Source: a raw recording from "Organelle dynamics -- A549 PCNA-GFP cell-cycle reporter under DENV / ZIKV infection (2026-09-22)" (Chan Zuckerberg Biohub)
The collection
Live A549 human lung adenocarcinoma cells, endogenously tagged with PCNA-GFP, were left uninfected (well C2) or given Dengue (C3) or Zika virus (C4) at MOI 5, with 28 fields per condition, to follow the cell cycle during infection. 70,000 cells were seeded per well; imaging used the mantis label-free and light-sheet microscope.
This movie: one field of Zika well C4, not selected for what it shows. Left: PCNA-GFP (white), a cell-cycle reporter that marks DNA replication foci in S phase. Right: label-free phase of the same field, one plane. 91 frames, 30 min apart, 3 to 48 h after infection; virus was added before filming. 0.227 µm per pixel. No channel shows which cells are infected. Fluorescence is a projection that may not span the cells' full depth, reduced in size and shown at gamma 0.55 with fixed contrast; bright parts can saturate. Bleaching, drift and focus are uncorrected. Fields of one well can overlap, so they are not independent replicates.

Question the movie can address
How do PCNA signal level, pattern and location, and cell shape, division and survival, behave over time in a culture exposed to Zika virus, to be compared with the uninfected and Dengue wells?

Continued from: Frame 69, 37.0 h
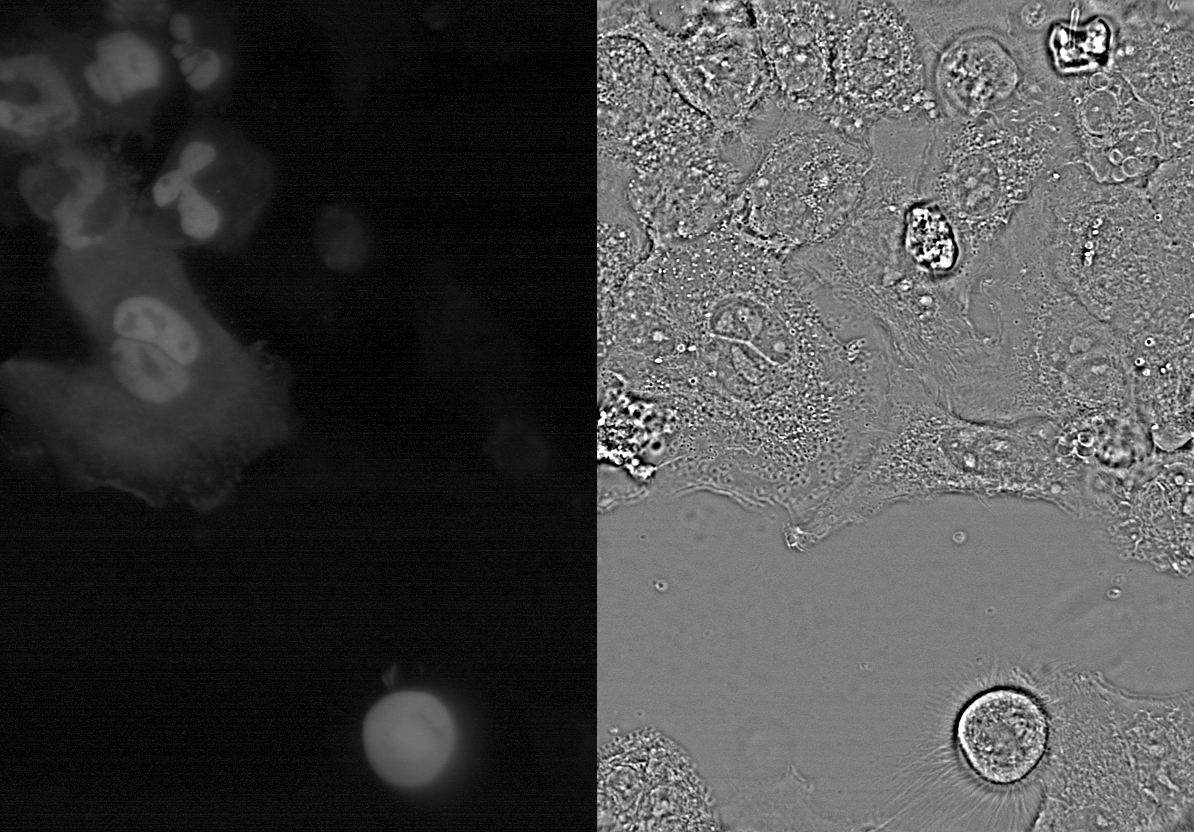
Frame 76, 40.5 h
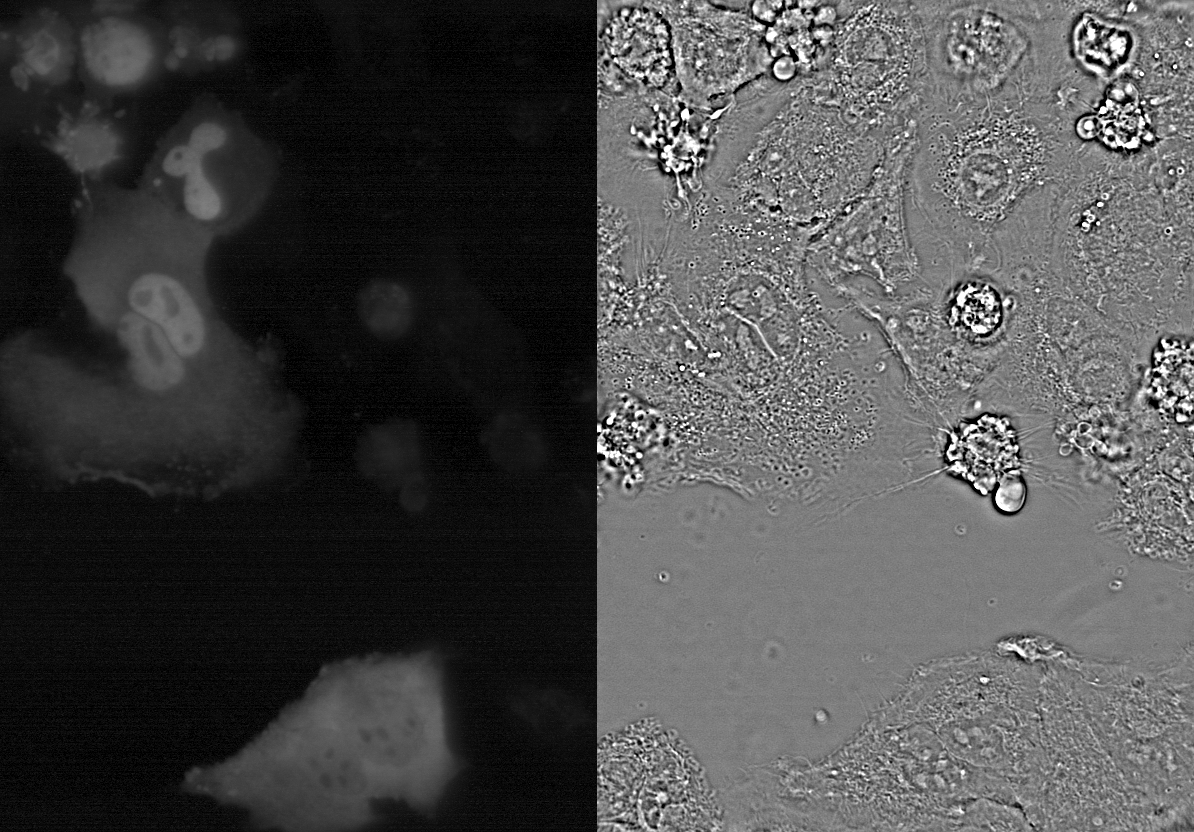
Death now reaches the PCNA-bright lineage. One of the two daughters with curved, hollowed nuclei blebs by 38.0 h, about 9 h after it first appeared, and by 40.5 h is a spiky remnant with PCNA no longer confined to a nucleus. Its sibling and one lobed-nucleus daughter are also blebbing at 40.5 h, so abnormal mitotic exit, infection or both may have made this family vulnerable. The other lobed daughter survives without foci. The first-pair sister neither replicates nor divides about 13 h after its last foci, so its G2 delay now looks like arrest.

PCNA-dim cells also die without dividing. The remaining vacuolated cell, after about 18 h with large vacuoles, contracts at 38.5 h and is a mass of blebs at 39.0 h; the elongated cell at the sheet margin collapses between 39.5 and 40.0 h. This clustering fits Zika cytopathic death, but infection is unmarked.

Mitosis persists: a mid-sheet cell rounds at 38.0 h, is two daughters at 38.5 h and these respread. The cell across the gap exits mitosis by 37.5 h with two PCNA-poor nuclei. PCNA then enters them but only about matches the cytoplasm at 40.5 h, suggesting weak import or retention. A fine boundary visible in phase runs between the nuclei from 38.5 h, so cytokinesis probably succeeded and two daughters lie side by side.

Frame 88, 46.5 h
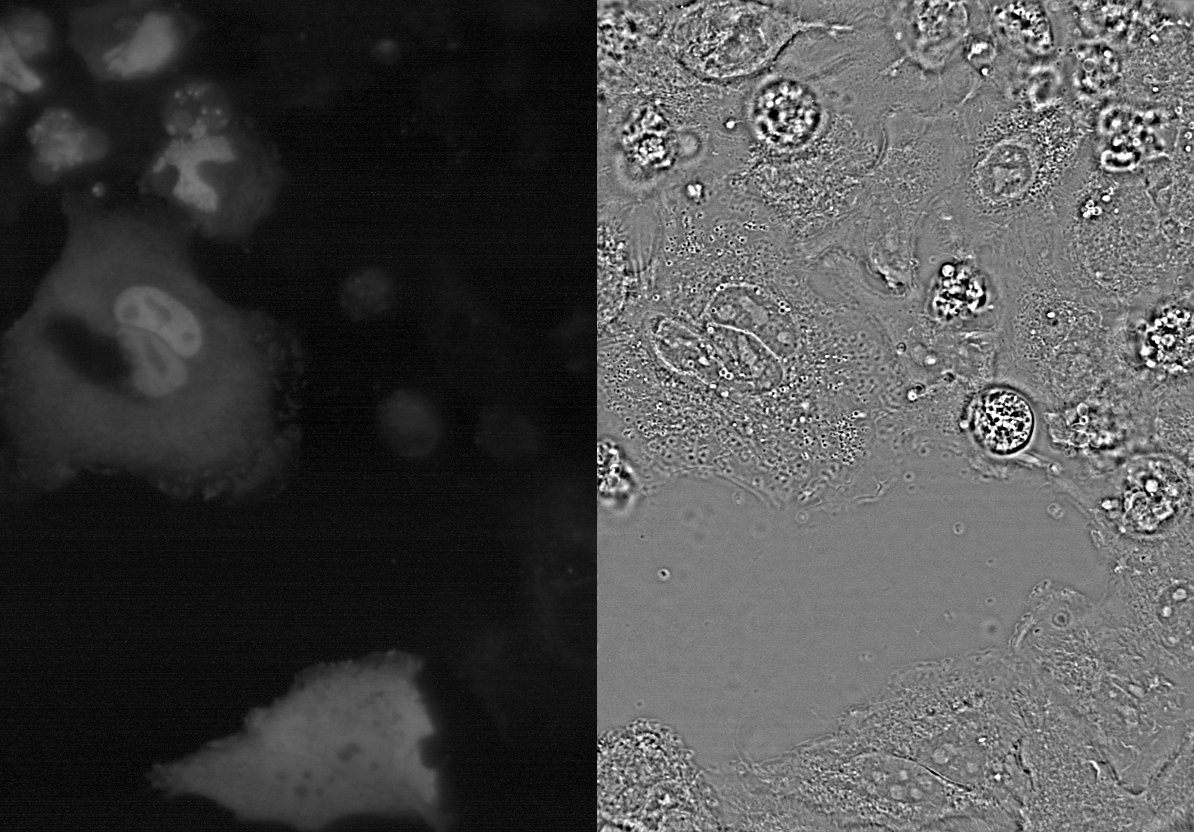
Death keeps spreading, and dying cells now pass from violent blebbing to rounded or fragmented bodies. The PCNA-dim cell that collapsed at the sheet margin loses its retraction fibres and is a smooth granular sphere by 43.5 h, perhaps swelling as its membrane fails. A flat right-edge neighbour rounds by 42.5 h and stays blebbed without dividing. Three dying PCNA-bright cells, the hollowed-nucleus daughters and one lobed daughter, round up with bright PCNA puncta; outside an intact replicating nucleus, these probably reflect aggregation or fragmentation rather than S phase.

Two survivors of this family are failing too. The remaining lobed daughter's nucleus becomes increasingly angular and ragged while its cytoplasm retracts. The first-pair sister, stopped after S phase for about 19 h, also shows an angular, creased nucleus by 46.5 h.

The two daughters across the gap still have roughly equal nuclear and cytoplasmic PCNA about 9 h after mitotic exit, with nucleoli dark. Daughters in uninfected fields concentrate PCNA within about 4 h, which strengthens the case for defective import or retention.

The binucleate cell survives and closes around a PCNA-poor, nucleus-like body visible in phase. It may be wrapping or engulfing a dim neighbour; fusion is less likely because that nucleus gains no PCNA.

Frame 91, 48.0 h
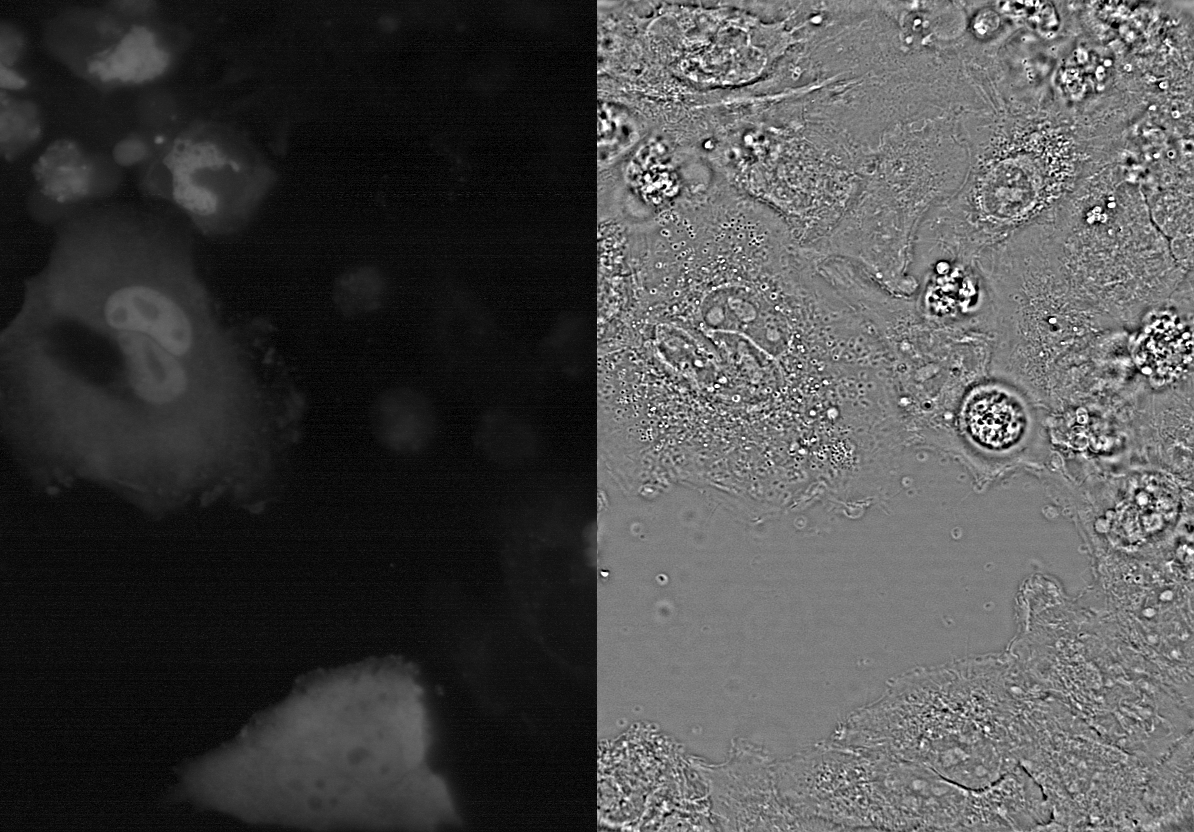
The PCNA-bright dying cell above the surviving lobed daughter breaks apart, completing a sequence of blebbing, rounding and disintegration. It becomes vacuolated by 47.0 h and loosens by 47.5 h; by 48.0 h only a low granular remnant and small PCNA-containing bodies remain. Its membrane probably ruptured, releasing soluble PCNA, although detachment of part of the corpse is possible.

The lobed daughter stays attached, but its C-shaped nucleus becomes more pitted around a PCNA-poor cytoplasmic hollow. A Zika factory could press there, but this nucleus was already misshapen after mitosis.

The two daughters across the gap still do not concentrate PCNA in their nuclei about 10.5 h after mitotic exit. The first-pair sister ends intact but undivided about 20 h after S phase. The binucleate cell ends the movie alive without having shown replication foci. Its PCNA-poor inclusion does not shrink, which favours wrapping or overlap over digestion.

Division has not stopped. Across the gap a flat PCNA-dim cell draws in on retraction fibres at 47.0 h, is rounded with a narrow waist at 47.5 h and is flat again by 48.0 h, probably a mitosis cut by the field edge. Late death and failed nuclear recovery fit Zika injury, but infection is unmarked.

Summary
PCNA clamps polymerases to DNA, so its pattern tracks each A549 cell's cycle: smooth nuclear signal in G1 and G2, foci in S phase, and dispersal through the cell in mitosis. Until about 16.5 h the cells cycle normally. The replicating cell passes from fine to clustered late-S foci, unloads its clamps by 15.5 h and enters mitosis by 16.5 h. The first daughters (from 4.5 h) spend about 8.5 h in G1, and one completes about 12.5 h of S phase and divides at 28-29 h.

Problems then accumulate. Daughters of the 16.5 h mitosis rebuild lobed nuclei and show no foci afterwards. The other first daughter finishes S phase by 27.5 h and never divides. Two PCNA-dim cells hold large vacuoles from about 21-22 h; both probably die, at about 32 h and 39 h. The first likely death comes at 23-25.5 h, with more from 26-28 h. Deaths cluster from 32-33 h and reach PCNA-bright cells by 38-40.5 h, passing from blebbing to rounding or fragmentation. Mitosis still occurs at 37-38 h and probably at 47-48 h, but the two daughters across the gap never regain concentrated nuclear PCNA by 48 h. The binucleate cell survives without showing S-phase foci.

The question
The movie answers this partly. It shows ordered S phases and divisions early (3-16.5 h), abnormal nuclei from about 19 h, one post-S cell stopped for about 20 h, and frequent death from 32-33 h. PCNA location changes informatively, but brightness trends are weak evidence, because few cells are bright and bleaching and focus are uncorrected. There is no uniform cell-cycle block, since some cells still divide late. The late timing fits Zika injury: infected A549 cells begin to round from about 24 h in other work (PMC9431523). In three uninfected fields the sheet closes with few dead bodies, whereas a second Zika field and a Dengue field also accumulate many, so death probably exceeds background. These are single wells without an infection marker, so no individual event can be assigned to Zika. Lobed nuclei are weaker evidence, because they also form in uninfected fields, where such cells still replicate and divide.

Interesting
1. PCNA stays roughly equal in nucleus and cytoplasm from 40.5 to 48 h in the daughters across the gap, though nuclei with nucleoli have reformed and a boundary separates the cells. Uninfected daughters concentrate PCNA within about 4 h. Import may fail or the envelope may leak; Zika infection alters the nucleoporins TPR, Nup153 and Nup98 in other work (PMC7354628). The observation is firm, the cause uncertain. Test with an NLS reporter, nucleoporin and lamin staining, and viral NS3 or dsRNA staining.

2. Sister cells part ways: one first daughter divides about 2.5 h after S phase, the other stays smooth and undivided for about 20 h. The surviving lobed daughter also shows no S phase for some 30 h. Checkpoint arrest is plausible, through p53-p21 or DNA damage, and so is infection; lobing alone is a poor explanation, because uninfected lobed nuclei replicate. Confidence is moderate for arrest, low for mechanism. Test with labelled histone, cyclin B1, p21 and damage-marker staining, and infection marking.

3. The binucleate cell outlives many neighbours without replicating, and late on surrounds a PCNA-poor nucleus-like body. Tetraploid arrest could explain the first, and wrapping or engulfment the second. Confidence is moderate for arrest, low for engulfment. Test with p21 and EdU, membrane labels and confocal z-stacks.

